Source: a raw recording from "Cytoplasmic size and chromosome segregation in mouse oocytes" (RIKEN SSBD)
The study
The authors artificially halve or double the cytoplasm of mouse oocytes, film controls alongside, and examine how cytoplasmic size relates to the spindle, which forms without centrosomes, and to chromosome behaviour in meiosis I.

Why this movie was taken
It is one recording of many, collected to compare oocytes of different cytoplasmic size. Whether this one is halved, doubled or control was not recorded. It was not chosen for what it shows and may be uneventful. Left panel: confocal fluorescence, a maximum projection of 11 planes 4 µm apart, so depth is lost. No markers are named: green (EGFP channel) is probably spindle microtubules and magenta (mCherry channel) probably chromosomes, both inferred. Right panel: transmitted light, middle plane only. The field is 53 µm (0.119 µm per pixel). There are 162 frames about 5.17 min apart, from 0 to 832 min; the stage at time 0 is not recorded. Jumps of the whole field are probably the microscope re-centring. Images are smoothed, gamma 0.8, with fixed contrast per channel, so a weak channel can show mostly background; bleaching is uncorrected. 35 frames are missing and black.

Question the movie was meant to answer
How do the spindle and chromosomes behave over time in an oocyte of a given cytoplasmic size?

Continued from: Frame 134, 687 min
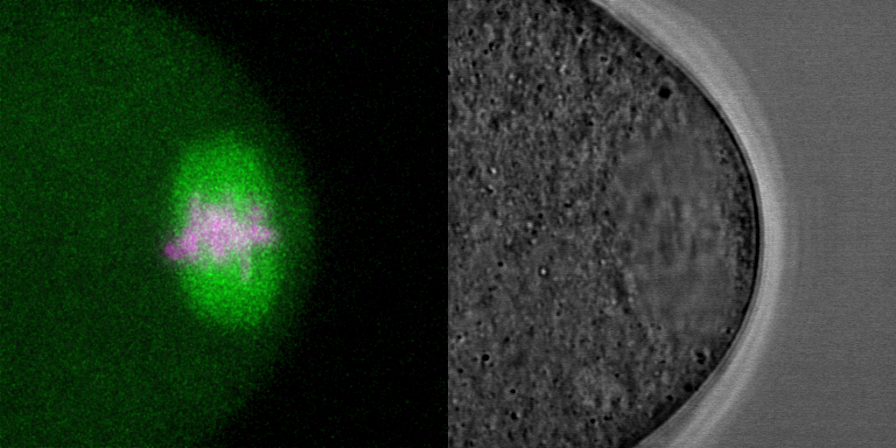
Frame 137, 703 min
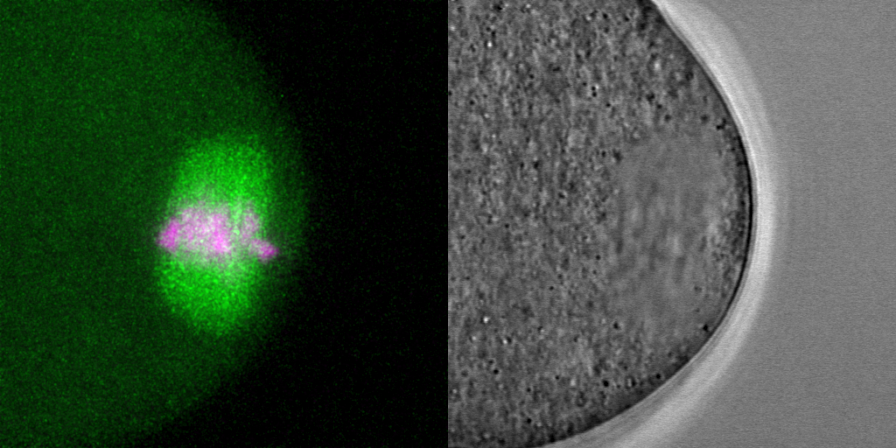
The oocyte keeps its main plate but still cannot hold every bivalent in it. The dense core of the plate is unchanged at about 6 µm deep along the spindle; only the outer span falls, from about 10 to 9 µm, as the thin strand that reached toward one pole blurs and is no longer distinct at 698–703 min. The body at the interior-facing edge now sits closer to the main row. The spindle stays near 23 µm long with no separating sets, so this is small-scale adjustment within metaphase, not anaphase.

The cortex-facing end goes the other way. By 693 min it has split into a small fork, and at 703 min a compact body protrudes beyond the spindle edge, with microtubule-rich space between the forked end and the main mass. The dimming at 687 min was therefore not a lasting capture, if this is the same bivalent. Poorly attached kinetochores there could still be sustaining the checkpoint.

The spindle's axis turns by roughly 15° while staying nearly parallel to the nearest cortex. Its centre remains about 10–11 µm away, without further approach.

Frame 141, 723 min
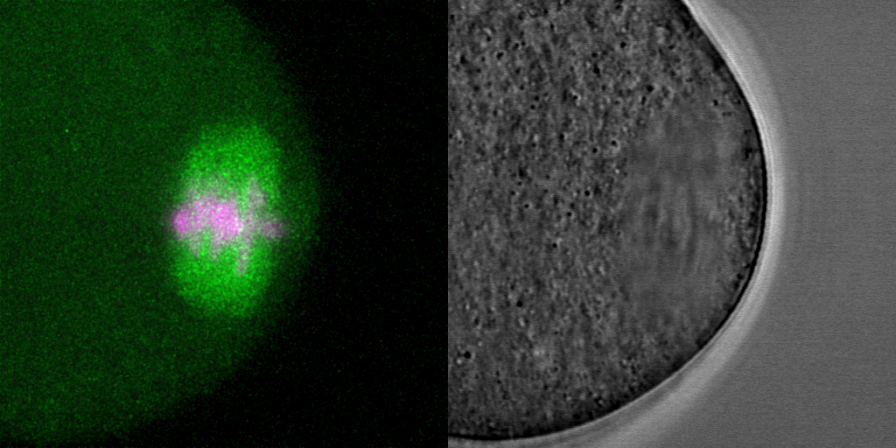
The oocyte is stretching chromatin farther toward the poles without pulling the chromosomes into two sets, so a stable plate has not formed. The dense central mass stays about 6–7 µm deep at the equator. By 718 min several fingers of chromatin extend from it toward the pole farther around the cortex, and at 723 min the longest reaches about 4 µm past the mass. Another arm points to the opposite pole, so chromatin near the cortex-facing end now spans about 11–12 µm along the axis.

Rods in transmitted light have become longer and more parallel, which supports bivalents under strong bipolar kinetochore pull. Uneven stretching could precede anaphase, but an unaligned bivalent or better focus also fits; the spindle is unchanged at about 23 µm.

The compact body at the cortex-facing edge persists but is fainter, probably because it moved in depth. The spindle centre remains about 11 µm from the cortex, without further approach.

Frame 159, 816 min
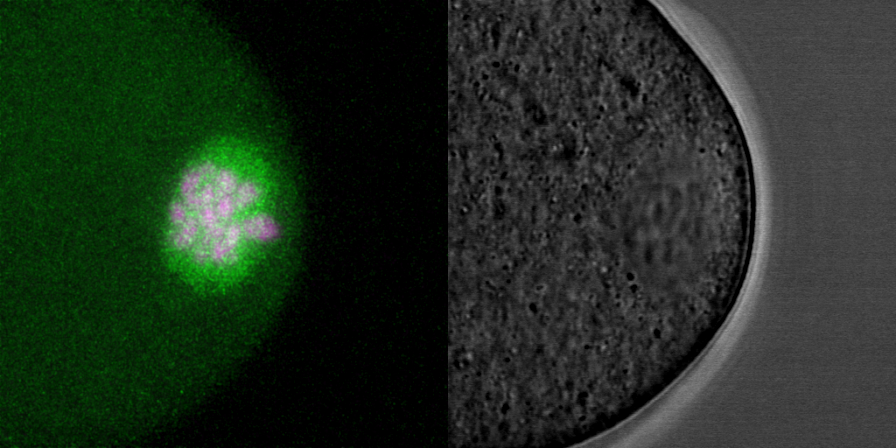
The oocyte did not enter anaphase. The stretched fingers seen at 723 min led to a looser plate, not to separating homologues. By 754 min the dense chromosome mass had deepened by about half, from roughly 5 to 8 µm at half its peak signal, while the outer span stayed near 11 µm and the spindle shortened only from about 23 to 22 µm. Such slight foreshortening suggests real loss of alignment as well as tilt. The spindle then shortened gradually to about 19 µm at 816 min, as its chromosomes resolved into a dozen or more rounded bodies and the rods in transmitted light became short dots. This later change is probably tilt, showing the plate's face and its bivalents partly end-on, rather than spindle collapse.

The compact body at the cortex-facing edge is bright again and still half outside the spindle, supporting its earlier dimming as a change in depth. Its weak attachments could contribute to checkpoint signalling, but elsewhere a few misaligned bivalents elicit only a weak response (PMC3898714), so other kinetochores may also be involved. Over 13 hours after breakdown, no polar body is visible. Oocytes elsewhere divided 7–9 hours after breakdown (PMC6168559), yet another oocyte of this set filmed the same day entered anaphase only about 12.7 hours after its own. This oocyte is therefore delayed, perhaps from conditions shared that day, and need not be permanently arrested. The spindle centre holds about 10 µm from the cortex.

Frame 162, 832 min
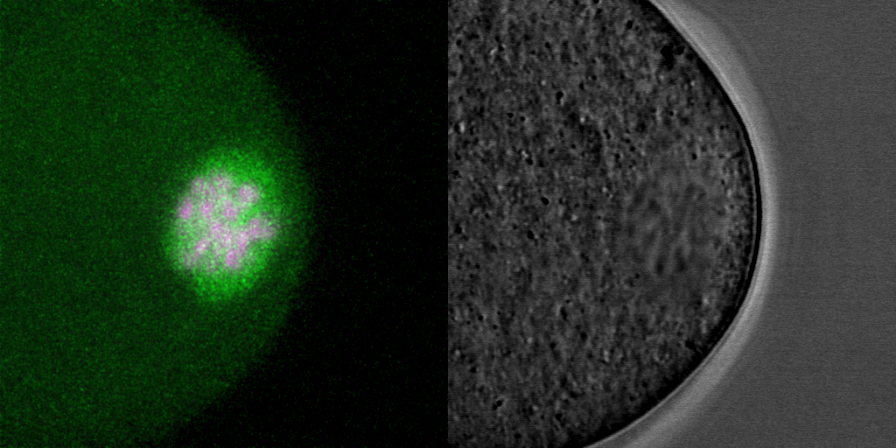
The oocyte ends the recording still in an imperfectly aligned meiosis I spindle, about 13.5 hours after breakdown, with no anaphase. The bivalents stay spread as a dozen or more bodies across about 12–13 µm, inside a probable spindle still near 19 µm long, so neither the loosening nor the apparent shortening has gone further. In transmitted light, the short dots become longer, curved rods by 827–832 min, probably bivalents seen more side-on after a slight tilt or focus change.

The compact body at the cortex-facing edge remains half outside the spindle to 822 min, then draws closer, and by 832 min it is fainter and largely overlaps microtubule signal. Microtubules may have captured it again, but earlier contacts did not last, and a roll or change in depth would look similar. Unstable attachment there could still be sustaining the checkpoint, though no marker here reports it.

The spindle centre remains about 10 µm from the cortex. It has more than halved its in-plane distance since 47–90 min, but has held still since about 590 min with its side, not a pole, toward the cortex. With cytoplasmic size unrecorded, neither the delay nor this partial approach can be attributed to it.

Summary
Mouse oocytes divide without centrosomes: MTOCs and chromatin build the spindle, kinetochores pull bivalents into alignment, and actin normally moves the spindle to the cortex for an unequal division. This oocyte began in prophase I, with condensed chromatin around its nucleolus. Its germinal vesicle broke down between 16 and 26 min, and by 47 min probable microtubules surrounded the chromatin as an apolar ball. Bivalents became separate over the ball, forming a probable belt around its core at 103–134 min. The spindle became bipolar from about 181 min, and bivalents approached the equator by 331 min. Thereafter they tightened into a plate and loosened repeatedly, while compact bodies came and went at the spindle's edge. The spindle approached the cortex slowly and incompletely: its centre lay 22–23 µm away at 47–90 min, about 14 µm by 240 min, then, after a long plateau and repeated pivots, 10–11 µm from 589 min to the end. No anaphase had occurred by 832 min, about 13.5 hours after breakdown, so the oocyte was delayed or arrested in meiosis I.

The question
The movie answers partly. It shows one oocyte's path clearly: compact chromatin (0 min), scattered bivalents in a newly bipolar, broad-ended spindle (181 min), a near-metaphase row (372 min), a body outside the spindle (589 min), and undivided chromosomes in a spindle lying parallel to the cortex about 10 µm away (832 min). It cannot show segregation, which never occurred, and changing tilt makes plate width and spindle length uncertain. Published mouse oocytes divided 7–9 hours after breakdown (PMC6168559), but another oocyte of this set filmed the same day, also of unrecorded size, entered anaphase only about 12.7 hours after its own, so slow timing may be shared rather than peculiar to this cell. The movie also cannot link behaviour to size. The visible arc fits a diameter near 61 µm until 155 min, roughly half a full-sized oocyte's volume if equatorial; later the cortex beside the spindle curves more sharply (arcs near 53–57 µm), so later arcs are a poor guide to size.

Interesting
First, a compact body stays at or beyond the spindle edge for much of 460–832 min, with apparent contacts that do not last; others lay outside at 186–264 min and later rejoined. The late one may be a poorly attached bivalent. Its position outside is fairly certain; its identity is not. One such body may not suffice to hold anaphase, since mouse oocytes elsewhere respond weakly to a few misaligned bivalents (PMC3898714). Kinetochore and MAD2 reporters would test this, and MPS1 inhibition should trigger anaphase if the checkpoint is holding it.

Second, the spindle's approach comes in two steps, one before about 240 min, while bipolarity is still being established, and one at 574–589 min, when it turns about 50° from nearly pole-first to parallel with the cortex. Pole-first orientation at 476–491 and 548 min brought no advance, so orientation and approach may be separable. I am fairly sure of the in-plane approach and moderately sure of the pivot, not of their cause; cell shape change may contribute to the first step. Actin imaging, formin-2 perturbation and 3D tracking would help.

Third, stretched chromatin fingers at 723 min precede a looser plate by 754 min. Lost attachments, or weakened cohesion under prolonged pull, could explain this, but so could tilt. Confidence is low; 3D kinetochore counts would show whether bivalents stayed intact.

